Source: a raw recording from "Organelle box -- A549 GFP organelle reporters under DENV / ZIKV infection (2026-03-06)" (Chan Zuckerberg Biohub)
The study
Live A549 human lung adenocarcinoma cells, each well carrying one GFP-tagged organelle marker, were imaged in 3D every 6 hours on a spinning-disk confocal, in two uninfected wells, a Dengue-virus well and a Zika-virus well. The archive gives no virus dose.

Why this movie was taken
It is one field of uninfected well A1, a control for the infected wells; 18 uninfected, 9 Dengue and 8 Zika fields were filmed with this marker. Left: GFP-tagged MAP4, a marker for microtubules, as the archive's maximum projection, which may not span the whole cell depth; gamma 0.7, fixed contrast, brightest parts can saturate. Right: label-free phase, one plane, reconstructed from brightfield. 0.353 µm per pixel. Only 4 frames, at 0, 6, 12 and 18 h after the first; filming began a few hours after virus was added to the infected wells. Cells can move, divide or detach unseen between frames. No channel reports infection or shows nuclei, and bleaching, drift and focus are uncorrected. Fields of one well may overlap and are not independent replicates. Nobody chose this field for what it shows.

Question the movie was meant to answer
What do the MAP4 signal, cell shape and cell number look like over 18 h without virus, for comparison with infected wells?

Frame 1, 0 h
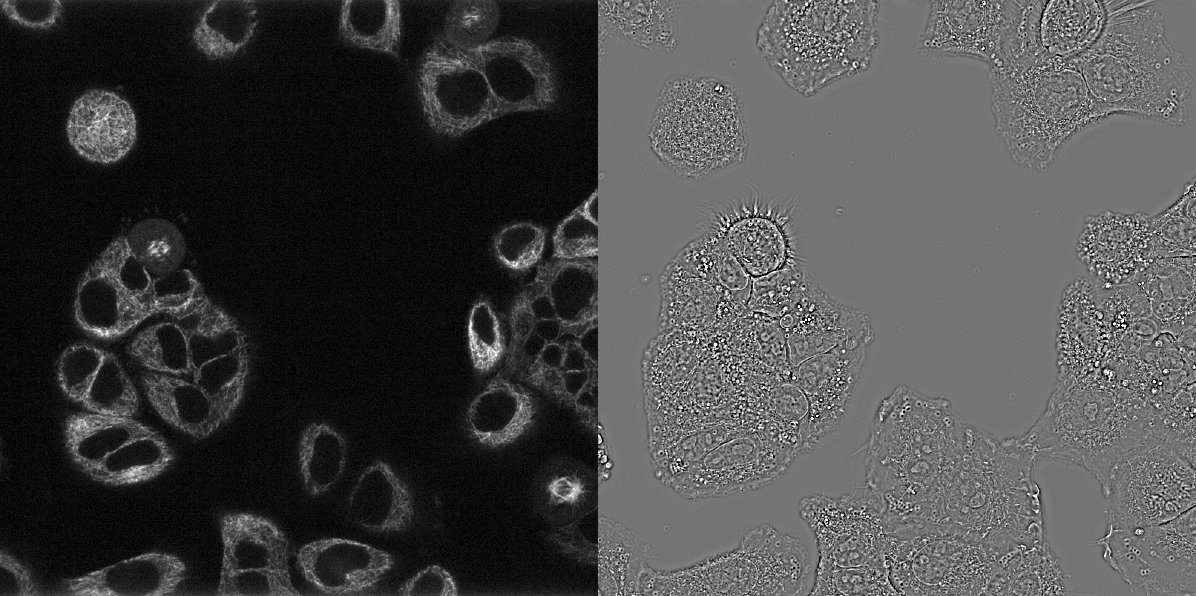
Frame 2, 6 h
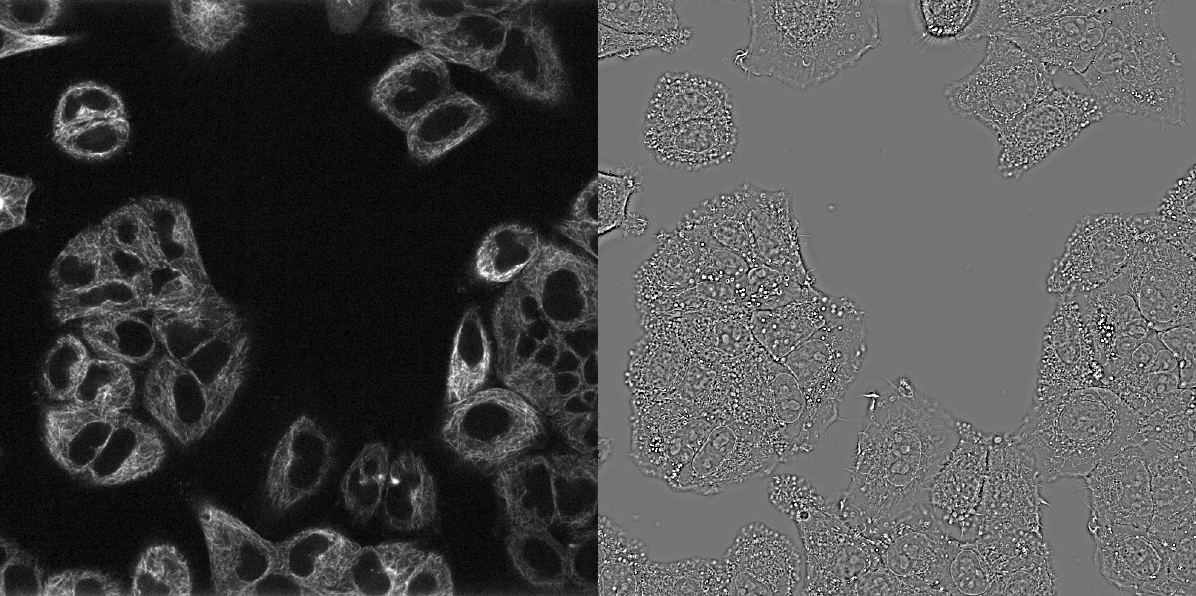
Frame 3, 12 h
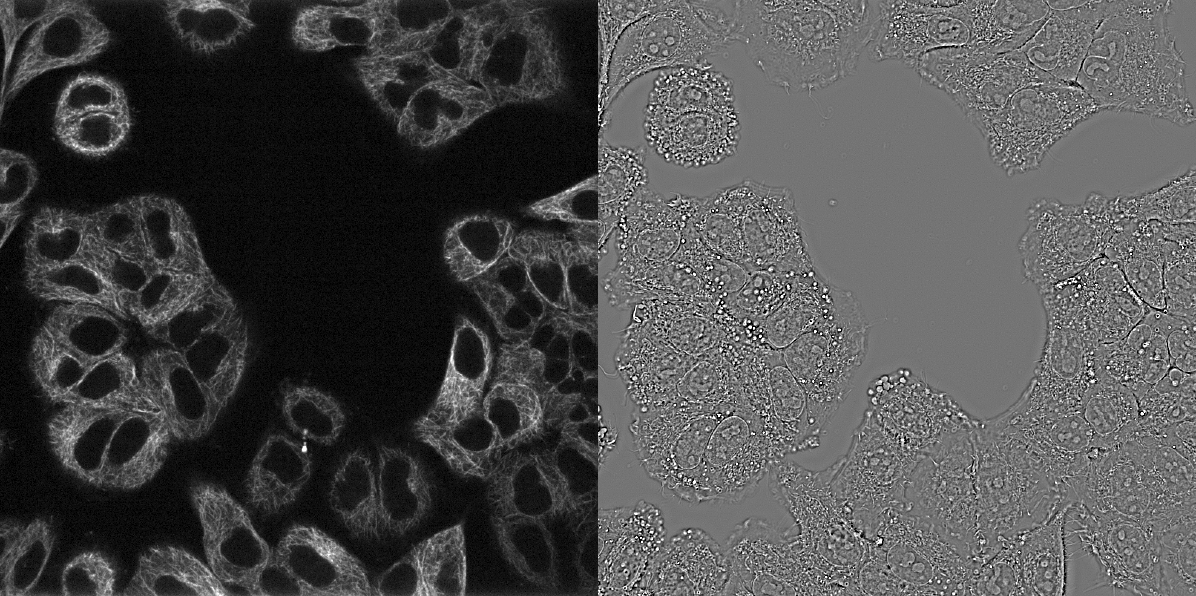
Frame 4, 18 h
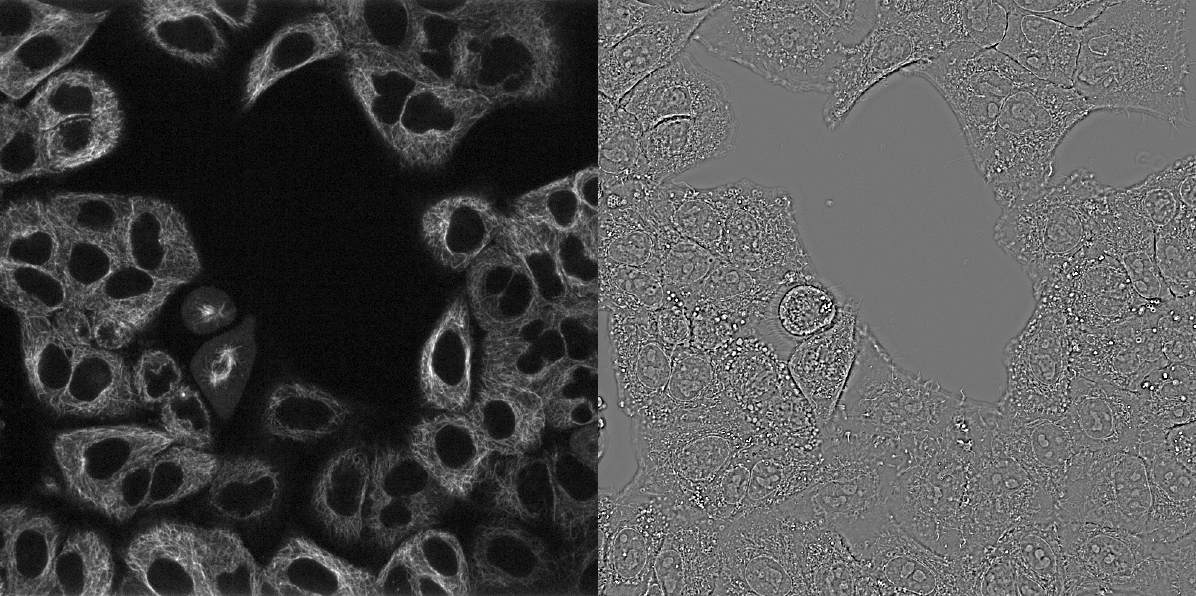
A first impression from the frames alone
Local burst of divisions in one island after a frame with no clear mitosis. At 18 h the left island holds two spindle-bearing neighbours, an adjacent small pair with a probable midbody, a second pair of very small meshed cells just inside the island, and a lower group where two nuclei have become three. At 12 h none of these cells was clearly mitotic. About four or five division events in adjoining cells therefore seem to fall within one interval, several of them probably within an hour or two of the last frame. Mitosis is short compared with a cell cycle, so such clustering is more than independent cycling readily gives. Possible causes are inherited cycle timing in a clonal island, or a local cue such as stretch or free-edge space as the island extended at 12 h. With one island and four frames, chance remains possible.

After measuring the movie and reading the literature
Several neighbouring cells divided within six hours
In one patch of about 14 uninfected lung cancer cells, about five divided or were dividing within one six-hour gap, closer together than random placing in that one image would usually give, but not seen in the other fields opened and explainable by chance or by related cells keeping similar timing.

The tests that would decide the cause, lineage tracking and minute-scale timing, cannot be run on four frames 6 h apart. What follows is one island in one field.

What is there. About 5 of 14 cells in an uninfected A549 island divided or were dividing between 12 and 18 h. Three events are seen: two neighbouring spindle cells and a small pair joined at a midbody-like dot. Two are inferred: a tiny pair just inside, and a lower pair of nuclei that became three. At 12 h none of the 14 looks mitotic. Maximum projection could confuse the two inferred events but not create the spindles, which phase supports.

Is the number unusual? No. With an assumed 22 h doubling time, 3.5 of 14 are expected and five or more has P = 0.25. Four in the last 2.5 h has P = 0.023 for one chosen island, but about 0.2 to 0.5 somewhere among 8 to 32 island-frames, and the window is a guess.

Is the grouping unusual? In this frame, yes at one distance. Five pairs of events lie within 42 µm against about one after shuffling (p = 0.004, also after allowing for all frames). Without the doubtful tiny pair it is p = 0.023, or 0.06 allowing for all frames; at 32 µm p = 0.10 with all events. The radius was one of four tried. The empty 6-12 h interval (0 of 14, P = 0.038) also leans towards shared timing. These results speak against chance alone, so I lower it to about 35%.

Does it repeat? No. The other 15 uninfected field-frames give one close pair against 1.76 expected (p = 0.85). None of 5 other movies shows such a burst; one has two neighbouring spindle cells. The test is weak, with 29 events and approximate nuclei, and 14 of 18 uninfected fields were not seen. The first reader's general claim, that such clustering exceeds independent cycling, is not established beyond this frame.

Cause (untested). Shared timing among related neighbours, plus chance, fits best, about 50%. Four cells in a compact quartet at 0 h stay undivided to 12 h and then all appear to divide, while the upper group divided in 0-6 h and rested. Against it, kinship was never observed, the lower pair is discordant, and within the island the dividers are only mildly compact (0.10). A free-edge or stretch cue is not needed: one pair is internal and the silent upper edge cells had recently divided.

Known. Colony synchrony beyond independent division is reported in marrow stromal colonies (PMC13473582), and kin-correlated cycle times in tracked cancer lineages. Only an untracked A549 example is added. No paper accompanies the data.

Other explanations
1. Local mechanical or free-edge cue, about 10%. For: both spindle cells and the midbody pair lie on the free-edge side. Against: the tiny pair is inside; other edge cells in the same frame do not divide; upper edge cells had divided in 0-6 h, so cycle phase explains their silence; no stretch measurement or perturbation exists. 2. Misread divisions, about 5% for the whole cluster, about 25% for either inferred event: tiny cells could be cells at another height or unhealthy cells. Dropping the tiny pair weakens but does not abolish the clustering in this frame. 3. Common synchrony of the culture: other fields show events at many times with no common peak at 18 h; low. 4. Mitotic delay piling cells up in M: only two are in M and at least one pair has finished; low, not testable at 6 h spacing. Projection or display artefact: a maximum projection can hide or overlay nuclei, so it could affect the two inferred events, but it cannot make spindles with smooth cytoplasm that the separate phase plane also shows as rounded or faceted cells. Excerpting matters more: the island, frame and window were picked because they looked striking.

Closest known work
Nearest, opened: PMC13473582: clonal marrow stromal colonies divide more synchronously than a non-interacting model allows and need kin correlations; same form (colony synchrony), but primary cells, with tracking. PMC7018508 (opened): neuroblastoma and mouse ES lineages; cycle lengths correlate up to second cousins, not explained by spatial inhomogeneity; tracked, other cells. PMC6299096 (opened): colon cancer cells; sister division-time correlation about 0.73, cousin about 0.34; shared fate under cisplatin not due to proximity. PMC6039982 (opened): A549 pedigrees under a toxin show sister correlations in death mode and sub-tree size; same cell line, not untreated mitotic clustering. PMC10530101 (abstract only): authors state stretch promotes mitosis via Piezo1 and ERK; supports the edge-cue rival in principle. Left as new: only one untracked example in A549; no new mechanism.

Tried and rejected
Pooled shuffle test of mitotic neighbours at 60, 90, 120 and 150 px, with and without this frame: p = 0.52, 0.50, 0.05, 0.09 with it; 1.0, 1.0, 0.85, 0.94 without. Re-run for this frame alone, with correction over frames, looser nuclei, and doubtful events dropped: 120 px clustering persists (p 0.004-0.023), which goes against a pure-chance reading. Positive control: the test registers this cluster at 120 px but not at 90 px, so it is weak. The shuffle treats all cells in a frame as exchangeable and fixes the number of events per frame. Events were hand-marked, knowing the claim, and checked on GFP and phase crops; one empty location, one doubtful multi-hole cell and a dot without a clear pair were dropped. Automatic nuclei under-count some 0 h frames (4 and 5 found where more are visible), so the null is approximate. Phase cross-correlation gave no usable shift. Infected fields were viewed but not put in the null. Not possible: lineage tracking, timing within the 6 h gap, a kin-versus-neighbour test.

